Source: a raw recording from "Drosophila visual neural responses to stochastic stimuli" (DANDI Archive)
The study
The authors alter ion channel expression in single cell types of the Drosophila motion-detection circuit and ask how the timing of excitatory and inhibitory inputs relates to the speed tuning of direction-selective T4 (light edges) and T5 (dark edges) cells. T4 receives excitation from Mi1 and Tm3 and inhibition from Mi4 and the amacrine cell CT1.

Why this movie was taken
It is one of many recordings from manipulated and control flies, not chosen for what it shows. This female fly carries RNAi against the calcium channel cacophony in CT1. T4 and T5 in the living optic lobe express GCaMP6f (brighter when calcium rises), imaged by two-photon at 930 nm. Left: fluorescence at fixed contrast. Right: dF/F against each pixel's 25th percentile in the clip, -29.0% (black) to +409.6% (white). The clip covers 0 to 59.69 s: 195 frames, about 0.31 s apart, each averaging 4 raw frames (1-780 of 12762), which blurs fast changes. Times assume 13 Hz; the series header says 3 Hz, taken to be an error. Lightly smoothed; apparently already motion-corrected, so black margins and jumps may occur. Stripes or uniform flicker are probably stray stimulus light. The session included sine-wave gratings, but the stimulus during this clip is not stored. Scale and orientation are unknown.

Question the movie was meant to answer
Where and when does calcium change in T4 and T5 neurons during a visual stimulus session in a fly with cacophony RNAi in CT1?

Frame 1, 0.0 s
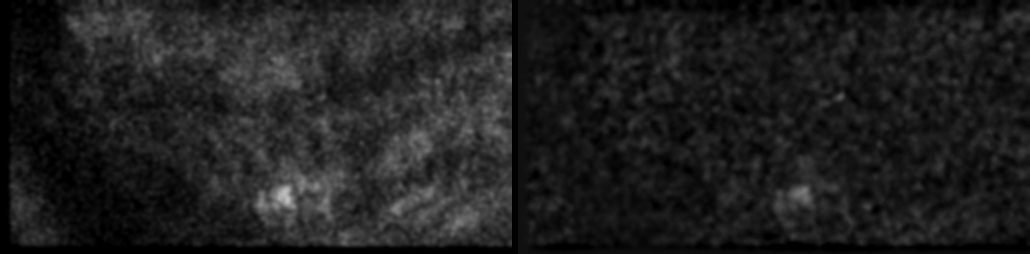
T4 and T5 neurons compute local motion direction in the fly's optic lobe. T4 dendrites lie in the medulla and T5 dendrites in the lobula; both send axons to the lobula plate, where four layers each represent one direction. Known work indicates that T4 compares fast excitation from Mi1 and Tm3 with spatially offset inhibition from Mi4 and CT1, and CT1 also inhibits T5. Neighbouring CT1 terminals act largely independently, so local calcium entry probably governs their GABA release. Knocking down cacophony, the main presynaptic voltage-gated calcium channel, should weaken that inhibition and could alter speed tuning or direction selectivity, though this clip has no control to show it.

At the start most of the population is quiet: GCaMP6f reveals diffuse neuropil with faint banding, and dF/F there is near baseline and mostly noise. The bands may be lobula plate layers, but the neuropil cannot be assigned with certainty. One small cluster of processes is the exception, bright and modestly above its own baseline, so its calcium is already raised. It could be a few T4/T5 terminals driven by a local stimulus, or spontaneous activity; without the stimulus record, the frame cannot tell which.

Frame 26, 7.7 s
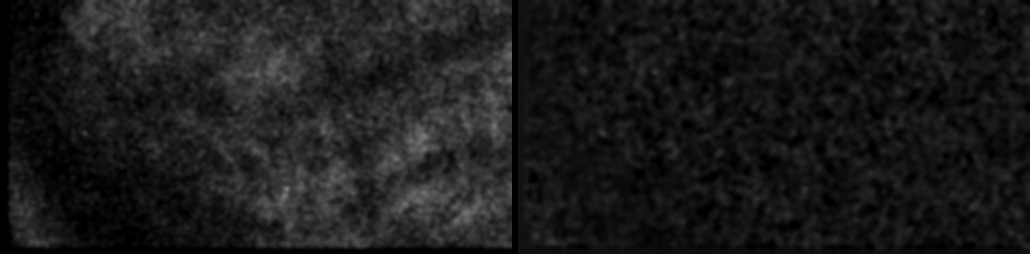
The T4/T5 population settles into rest. The one active cluster loses more than half of its dF/F within 0.3 s, is close to baseline by about 0.6 s and stays there through 7.7 s, with no sustained or spreading response elsewhere. The surrounding banded neuropil remains recognisable and in place, so a large shift of the imaging plane is an unlikely cause of the loss. The drive to those few processes probably ended, letting calcium pumps and buffers clear the ion while GCaMP6f released it. In mammalian dendrites GCaMP6f signals fall by half in roughly 0.3 s after a short burst [PMC5138832], so the probe can follow a drop this quick, although calcium itself may have fallen sooner.

Such quiet is expected of cells that respond weakly to static or uniform scenes, so probably no effective motion stimulus is present. If CT1 inhibition is weakened here, that has not produced obvious ongoing bursts; Mi4 and other inhibitory inputs, or incomplete knockdown, could explain this. A steady rise in resting calcium would escape notice, because dF/F is measured against each pixel's own low values.

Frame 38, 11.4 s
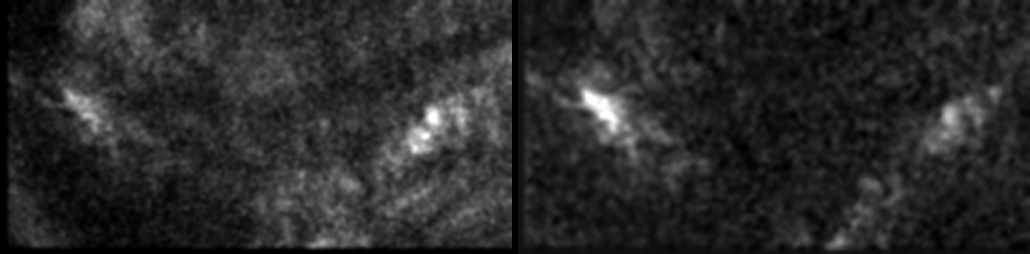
T4/T5 cells leave rest in turn at separate sites, as expected if motion drives different direction or retinotopic channels rather than the whole population. The first to stir is tissue at the field's corner, beyond a dark gap: it brightens from 8.3 s, peaks near 8.9 s and fades before 11 s. A compact patch in the banded neuropil starts to rise near 9.5 s, climbs until about 10.8 s, then begins to fall by 11.4 s, when weaker signal extends along the same band. Its separate bright spots are probably individual axon terminals or small groups of them, and its confinement to one band fits a single lobula plate layer. A fainter strip farther along joins in from about 10.2 s.

Across the field, an elongated cluster with fine side processes is silent at 10.8 s, begins to rise at 11.1 s and is strongly active at 11.4 s. Nothing visible spreads between the two sites, so they probably receive separate drive, perhaps after the stimulus changed direction or position. The second group's larger dF/F partly reflects its dim baseline. Weaker CT1 inhibition might enlarge these responses, but this clip cannot test that.

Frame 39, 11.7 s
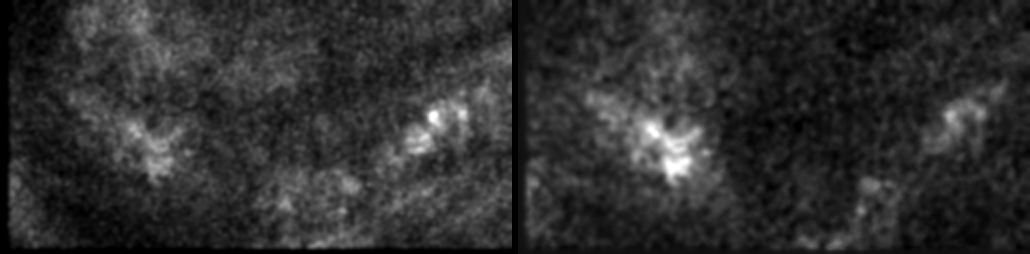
T4/T5 activity on the side opposite the banded neuropil passes from one group of processes to its neighbours. The elongated cluster that was strongly active at 11.4 s has lost more than half of its dF/F, while adjoining branched processes farther along the same strip, about a quarter as active one frame earlier, now carry the peak. The banded group barely moves and fades only a little, so a whole-field shift is unlikely, though local tissue movement is not excluded.

T4/T5 cells are arranged retinotopically, so a moving edge would probably excite neighbouring columns in turn like this. Spread within single neurons should be much faster, making a handoff between cells more likely. The branched shapes could be dendrites or terminals.

The first cluster's drop within about 0.3 s implies a brief calcium pulse, cleared about as fast as GCaMP6f can report. Mi4 or residual CT1 inhibition may help end it, but neither is visible here.

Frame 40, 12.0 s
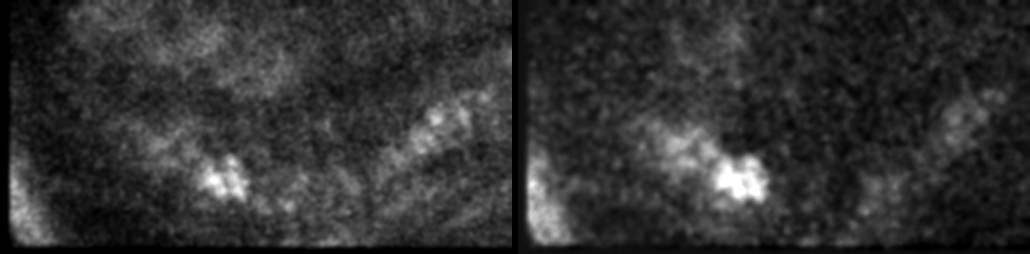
T4/T5 calcium activity moves another step along the same strip and in the same direction, as expected if a moving edge or grating bar is driving successive retinotopic columns. A compact, lobed group of processes, barely above baseline at 11.7 s, now carries the peak, while its branched predecessor has dimmed. The predecessor's forked side branch remains recognisable in place, so the cells are handing on activity rather than the tissue sliding. Its leftover signal probably reflects calcium still being cleared and GCaMP6f unbinding. Three neighbouring sites peaking in consecutive frames make random spontaneous firing less likely. A weak patch also rises in the diffuse neuropil opposite the strip, level with the strip's own active site, as if one straight front crossed both.

The banded group keeps losing dF/F, so its drive has probably ended. Beyond the dark gap, the corner tissue that stirred near 8.9 s brightens strongly within one frame. Its outline keeps its place as it does so, making recruitment of another T4/T5 region more likely than tissue sliding into view, though a focal shift is not excluded. The sweep shows that brief, ordered responses persist with this knockdown, but not whether CT1 inhibition has changed.

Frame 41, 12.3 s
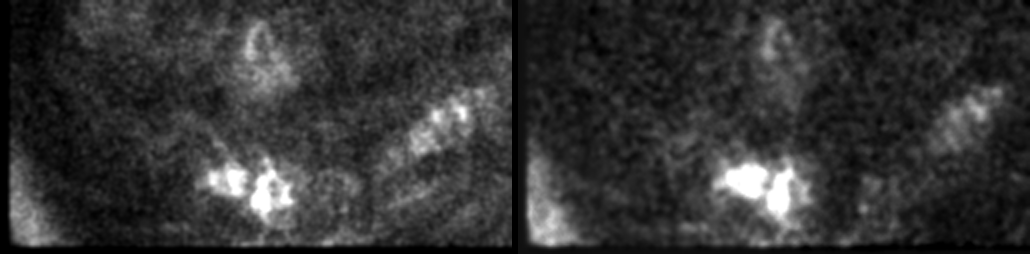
The T4/T5 sweep advances another step along the strip, but this time the leading processes join their predecessor instead of replacing it. The lobed group active at 12.0 s stays in place with calcium still high, while a separate branched group just beyond it rises from near baseline to strong dF/F. The branched processes that peaked at 11.7 s have fallen to under a quarter of that peak. This order still fits a moving edge or bar crossing neighbouring retinotopic columns. The overlap probably reflects continuing drive plus GCaMP6f unbinding, with both sites perhaps caught within one frame's average. Prolonged firing from weaker CT1 inhibition is possible but untested.

The banded group brightens modestly instead of continuing to fade, so its drive may not have ended as I suggested at 12.0 s. In the formerly diffuse neuropil opposite the strip, activity steps from the weak patch of 12.0 s to a loop of processes farther along, still roughly level with the strip's front. The two advance in the same direction by similar amounts, so one stimulus edge probably drives both; a focal shift explains this poorly. The corner tissue stays bright.

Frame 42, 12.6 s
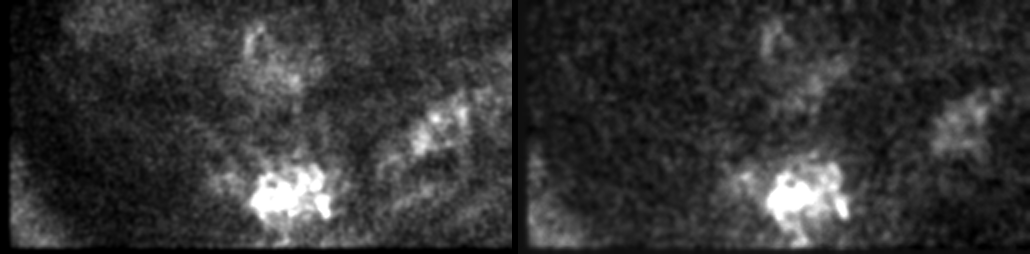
T4/T5 activity advances again along the strip, and the cells behind it switch off sharply. The lobed group that stayed active at 12.3 s loses more than half of its dF/F, while the branched group beside it stays strongly active. Farther ahead, a ring of fine processes and a separate elongated spot, faint or silent before, now rise. Their separate outlines suggest newly recruited neurites of neighbouring cells, as expected if a moving edge reaches the next columns.

The lobed group's drop within about 0.3 s means GCaMP6f unbinding explains less of the 12.3 s overlap than I suggested; its drive probably continued into that frame and then stopped. Whether inhibition helped end it cannot be told.

In the neuropil opposite the strip, the loop fades slightly as a neighbouring streak appears, a weaker handoff that keeps level with the strip's front. The corner tissue loses about half of its signal, so its activation was brief. The banded group changes little.

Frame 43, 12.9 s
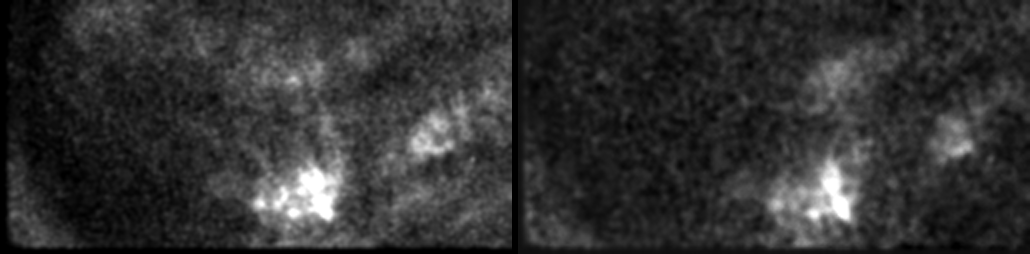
T4/T5 activity moves fully onto the leading processes, so the sweep continues one more step. The branched group that dominated at 12.6 s loses about half of its dF/F, or more, within about 0.3 s, repeating the lobed group's abrupt switch-off. The elongated spot ahead of it holds its place while broadening. Beside it, where the ring of fine processes was only moderately active, a strong spindle-shaped process with a thin taper now stands out. Since the spot stays put, sliding tissue is a poor explanation; successive recruitment of neighbouring cells fits better.

In the neuropil opposite, the loop has gone quiet and the streak has grown into a broader patch, displaced in the same direction as the main sweep and again nearly level with it. This strengthens the parallel-handoff reading and makes a focal shift less necessary to explain the loop. One moving edge probably drives both sites, perhaps through matching retinotopic positions in different layers or neuropils. The banded group stays active but becomes more confined.

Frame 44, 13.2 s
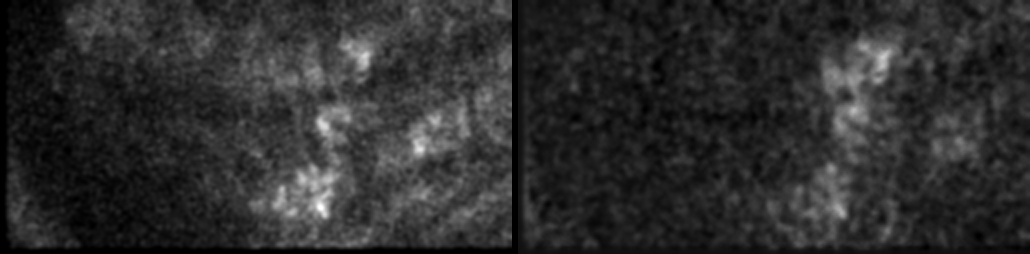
T4/T5 activity leaves the spindle-shaped process and elongated spot, which lose more than half of their dF/F within about 0.3 s. A hooked group of processes between them and the opposite patch, barely active at 12.9 s, now rises moderately. It probably belongs to the next cells recruited. Its dF/F is well below the earlier peaks, perhaps because fewer or less strongly driven neurites lie in focus, or because the drive is waning.

The opposite patch persists and gains a compact, brighter cluster at its far end, so its own handoff continues. The strip, the hooked group and this patch now form one chain lying across the direction of travel, and the strip and opposite neuropil have kept nearly level since about 12.0 s. That is what a single straight edge would do if one retinotopic axis runs the same way through all of this tissue, whether it is one neuropil or several. The banded group loses much of its dF/F, so its drive is probably falling too.

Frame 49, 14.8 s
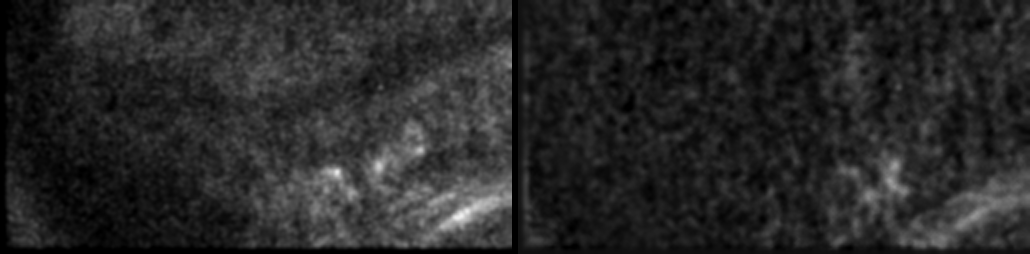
The T4/T5 sweep ends. The hooked group and the opposite patch lose most of their dF/F together by 13.5 s and are almost quiet by 13.8 s, with no further cells clearly recruited beyond them; this fits one edge leaving the receptive fields of both sites. In the roughly 2 s from 11.4 to 13.2 s the active front crossed about half of the field at a nearly steady pace. Recordings from four other flies, two of them genetic controls, also show activity crossing the field at about this time, so the sweep is probably locked to the visual stimulus rather than spontaneous or a product of the knockdown.

A new site then takes over. A narrow streak parallel to the neuropil bands, at the edge on the strip's side, appears faintly at 13.5 s, strengthens to about 14.5 s, and is beginning to fade and separate into strands by 14.8 s. It could be axons or terminals in another lobula plate layer, activated by a different direction. Its edge position leaves tissue moving into focus as an alternative.

At 14.8 s, small branched processes between the strip and the banded group also rise, probably freshly driven neurites.

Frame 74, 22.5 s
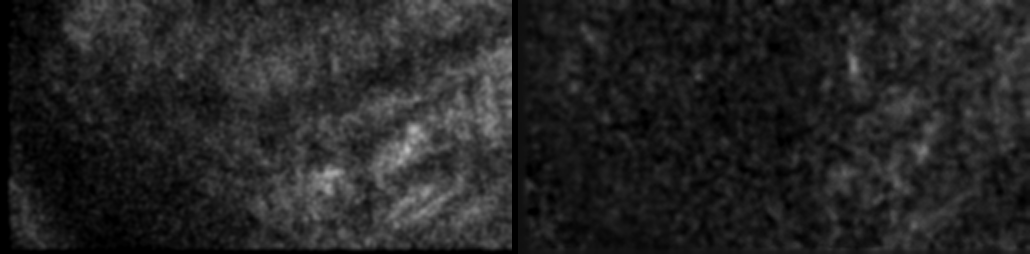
T4/T5 activity stays with one small group of processes, then the population returns to rest. A compact forked group next to the branched processes that rose at 14.8 s lights up at 15.7 s, holds a strong, steady signal in the same place until about 17.2 s and is near baseline by 18.2 s. Cells in the earlier sweep were active for only a frame or two each, so this site was probably driven for longer or repeatedly, perhaps by a local stimulus or successive grating bars. Prolonged firing from weaker CT1 inhibition, or spontaneous activity, could look the same.

A short neighbouring process, raised since 14.8 s, fades after 16.0 s, and the edge streak falls to near baseline by 17.2 s.

The cells then stay mostly quiet, apart from weak signals in the banded neuropil near 20 s and in its corner until about 21.8 s. By 22.5 s weak dF/F appears at several sites on the banded side. This could be the beginning of broader drive; the resting texture there is no sharper than before, so a focal shift is not needed to explain it.

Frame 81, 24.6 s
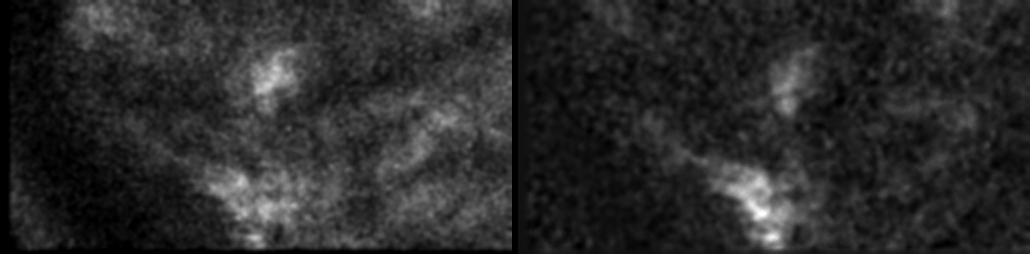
T4/T5 cells fire in a second ordered sweep after several seconds of near rest, as expected if another moving edge or bar crosses their visual field. A small group of processes on the side opposite the banded neuropil activates at 23.4 s. By 24.0 s a broader branched cluster farther along that margin carries the calcium, with the start already fading. The peak then moves on at 24.3 and 24.6 s, leaving only a thin, weak tail. This is the first sweep's direction and nearly its pace. The banded neuropil stays recognisable and mostly quiet, so successive recruitment of neighbouring cells fits better than sliding tissue.

At 24.6 s a separate patch in the diffuse neuropil switches on, silent one frame earlier and nearly level with the strip's front. The first sweep also had a second active site that kept level, which supports one straight edge driving both.

The corner tissue that flared during the first sweep stays at its resting level this time. The two stimuli therefore probably differed, perhaps one light edge and one dark edge, with T4 and T5 unevenly represented across the field.

The weak banded-side signals at 22.5 s faded by 23.1 s, so they were not the start of broader drive. Brief, ordered responses persist with CT1 knockdown.

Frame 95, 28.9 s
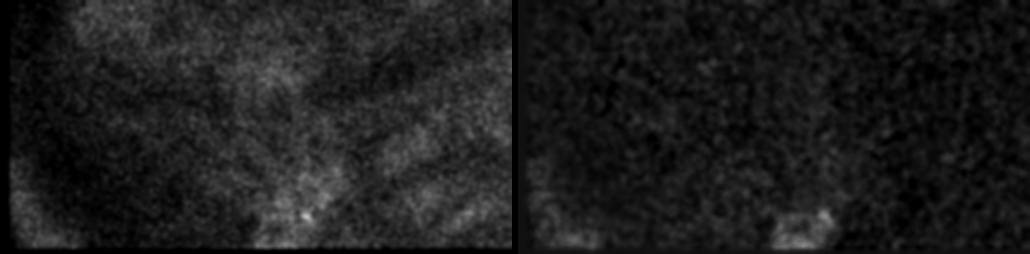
The second T4/T5 sweep runs on for three more frames, then the population returns to rest. Between 24.9 and 25.5 s calcium passes from the branched cluster to neighbouring processes nearer the banded neuropil, where several bright spots, probably separate terminals or neurites, stand out while the earlier cluster fades. The patch in the diffuse neuropil dims after 24.9 s, so its response was brief, and a weak spot farther along, by the banded corner, follows at 25.5 s. By 26.2 s only weak remnants survive, and by 26.8 s most cells are near baseline, as expected if the edge left their receptive fields or the stimulus ended. Calcium clearance therefore still works promptly with CT1 knockdown.

One small site at the field's edge behaves differently: visible by 26.8 s, it persists and grows into a hook, then a small ring of processes by 28.9 s. This could be sustained local drive, but the corner tissue also brightens slightly and a thin margin of the field comes into view here, so slow tissue displacement is a serious alternative, even though the bands elsewhere stay recognisable.

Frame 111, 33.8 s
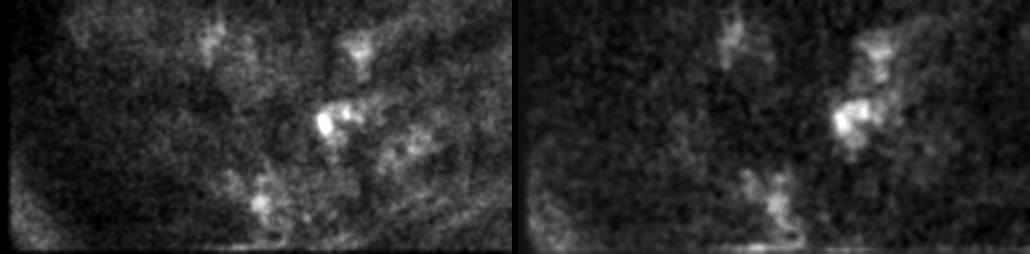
T4/T5 cells leave rest at several separate sites together, a wider recruitment than the start of either earlier sweep. At 32.9 s only a faint rise appears, in branched processes near the field's edge and in one corner of the banded neuropil. By 33.8 s those branched processes are clearly active, and two strong groups beside the banded neuropil, silent one frame earlier, and a patch in the diffuse neuropil have joined them, while the banded corner has faded. One stimulus probably drives several columns or retinotopic maps, as a grating with several bars could. Weaker CT1 inhibition might widen recruitment, but this remains untested.

Before this, the edge ring shrinks to one sharp spot that keeps its place and stays active until about 31.4 s, gone by 32.0 s. Counted from 26.8 s, that small site was active for nearly 5 s, far longer than cells in the sweeps. A genetic control fly also shows activity lasting from about 25.5 to 33 s, so weakened CT1 inhibition is not needed to explain such persistence.

The corner tissue beyond the dark gap brightens from about 32.9 s, before the strong groups and with its outline in place, so it is probably being driven again rather than moving. The banded layers hold their place too.

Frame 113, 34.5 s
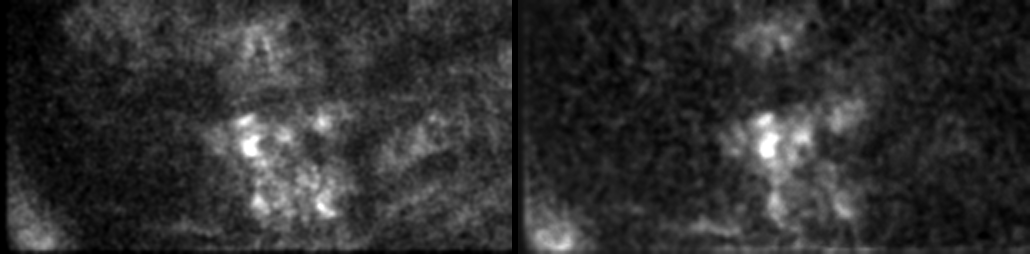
T4/T5 cells turn the scattered recruitment into a third ordered handoff, now running away from the banded neuropil. The strongest group stays in place and intensifies at 34.2 s while a small spot lights up on its far side. By 34.5 s the first group has lost about half of its dF/F or more, the spot persists, and a bright pair of processes beyond it, only diffusely active one frame earlier, carries the peak. The patch in the diffuse neuropil stays level with them. This heads opposite to the first two sweeps, so the stimulus has probably reversed.

Nearer the field's edge, a separate compact group flares at 34.2 s and weakens. The branched spot beside it dims, then returns in the same place. The bands blur slightly at 34.2 s and the tissue shifts a little, so brief movement could explain that dip. It fits the stepwise main handoff less well, and it does not fit the corner tissue, which keeps brightening without changing its outline.

Several groups overlap here; multiple grating bars or weakened CT1 inhibition could do this.

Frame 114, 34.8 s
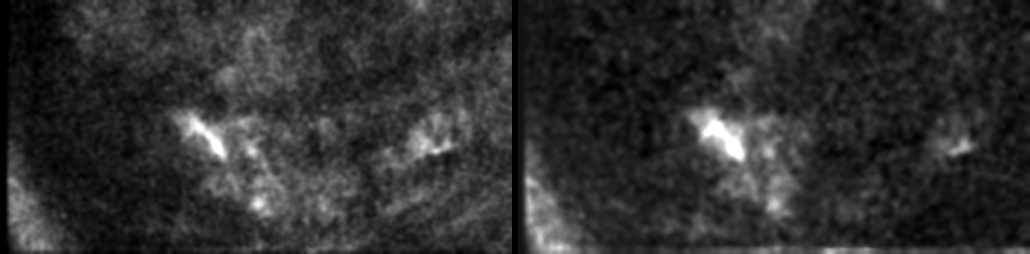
The third T4/T5 sweep takes another step away from the banded neuropil. The bright pair that carried calcium at 34.5 s loses nearly half of its dF/F within about 0.3 s, while a slender process just beyond it, only weakly active before, now carries the peak. A smaller spot near the field's edge holds its position, so sliding tissue does not readily explain this step. Successive recruitment of neighbouring columns by a moving edge or bar remains the better explanation, and the pair's decline again shows that brief responses survive the CT1 knockdown.

The diffuse-neuropil patch and the branched spot near the edge change too: the patch fades while the spot holds, so the earlier wide overlap is narrowing and gives little support for prolonged firing. The corner tissue reaches its peak, as it did midway through the first sweep but not the second. The repeat, at a matching stage of a sweep, makes stimulus drive more likely than movement there. Meanwhile, a small group in the banded neuropil rises modestly, perhaps terminals in another direction layer or at another retinotopic position.

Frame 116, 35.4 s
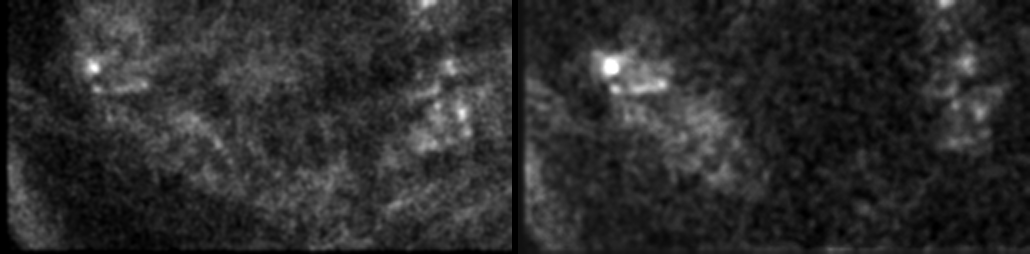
The third T4/T5 sweep reaches cells still farther from the banded neuropil. Calcium in the slender process falls over two frames while signal first spreads thinly along the strip and lights a faint short process. By 35.4 s that process is stronger and beaded, and a compact spot beside it, not distinct one frame earlier, carries the peak. These are probably varicosities or terminals of the next cells recruited. The diffuse trail behind them could be probe decay plus residual drive. The small positional jitter of the fading process is far too short to account for this jump.

On the banded side, the small active group spreads into several separate spots toward the field's edge while its original position weakens. This makes recruitment of neighbouring terminals likely and suggests a weaker parallel handoff, perhaps driven by the same stimulus. The corner tissue fades as the sweep moves on, as it did in the first sweep; slight tissue movement accompanies this, since a thin margin of the field comes into view, but it does not account for the handoff.

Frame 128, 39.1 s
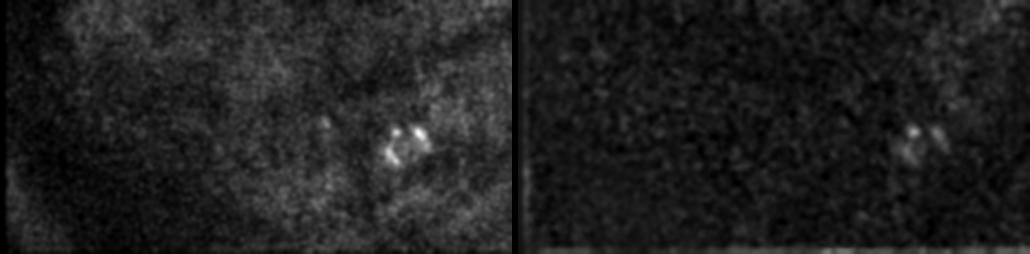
The third T4/T5 sweep ends, while calcium in the banded neuropil outlasts it. The compact spot and beaded process at the sweep's front fall to a quarter of their peak or less by 36.0 s and are near baseline by 36.3 s, with no cells recruited beyond them, probably because the moving edge left their receptive fields.

The banded terminals behave differently. Their activity is highest near 36 s, just as the sweep's front goes quiet, stays moderate and shifting until about 37.2 s, then fades unevenly to weak signal by 38.5 s. This is too long for GCaMP6f decay alone, so their drive probably continued or was renewed, making a simple parallel handoff from the same edge less likely. Weakened CT1 inhibition could prolong it, but so could another stimulus.

By 39.1 s a few compact spots sharpen at the band's margin, in the same place as terminals active near 10.8 s, so known terminals are probably driven again. Their modest dF/F partly reflects an already bright baseline, and a slight focal shift remains possible.

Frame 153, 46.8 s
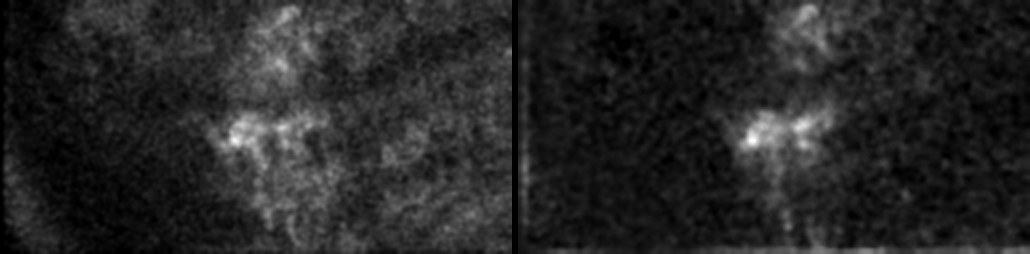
T4/T5 cells rest for several seconds, then fire in a fourth sweep. The compact terminals at the band's margin are quiet by 40.3 s, so their calcium rise was brief. From then to 45.5 s the neuropil shows only faint, passing signals in the banded corner, as expected without effective motion drive. CT1 knockdown therefore does not leave these cells continuously bursting.

At 45.8 s processes at the banded side's corner begin to rise, and by 46.2 s they are strongly active. They fade as signal reaches thin neurites and a central group at 46.5 s. By 46.8 s a broad, branched group farther from the banded neuropil carries high calcium, with thin neurites trailing toward the field's edge, and a patch in the diffuse neuropil lies nearly level with it. The bands hold their place, so tissue movement is an unlikely cause. Activity runs away from the banded neuropil, as in the third sweep, and one straight edge probably drives both sites. The corner tissue beyond the dark gap stays at rest, as in the second sweep.

The second sweep followed the first, and this one the third, by about 12.3 s, as a fixed stimulus schedule would give. The response's breadth could reflect several columns driven together or weaker CT1 inhibition, which remains untested.

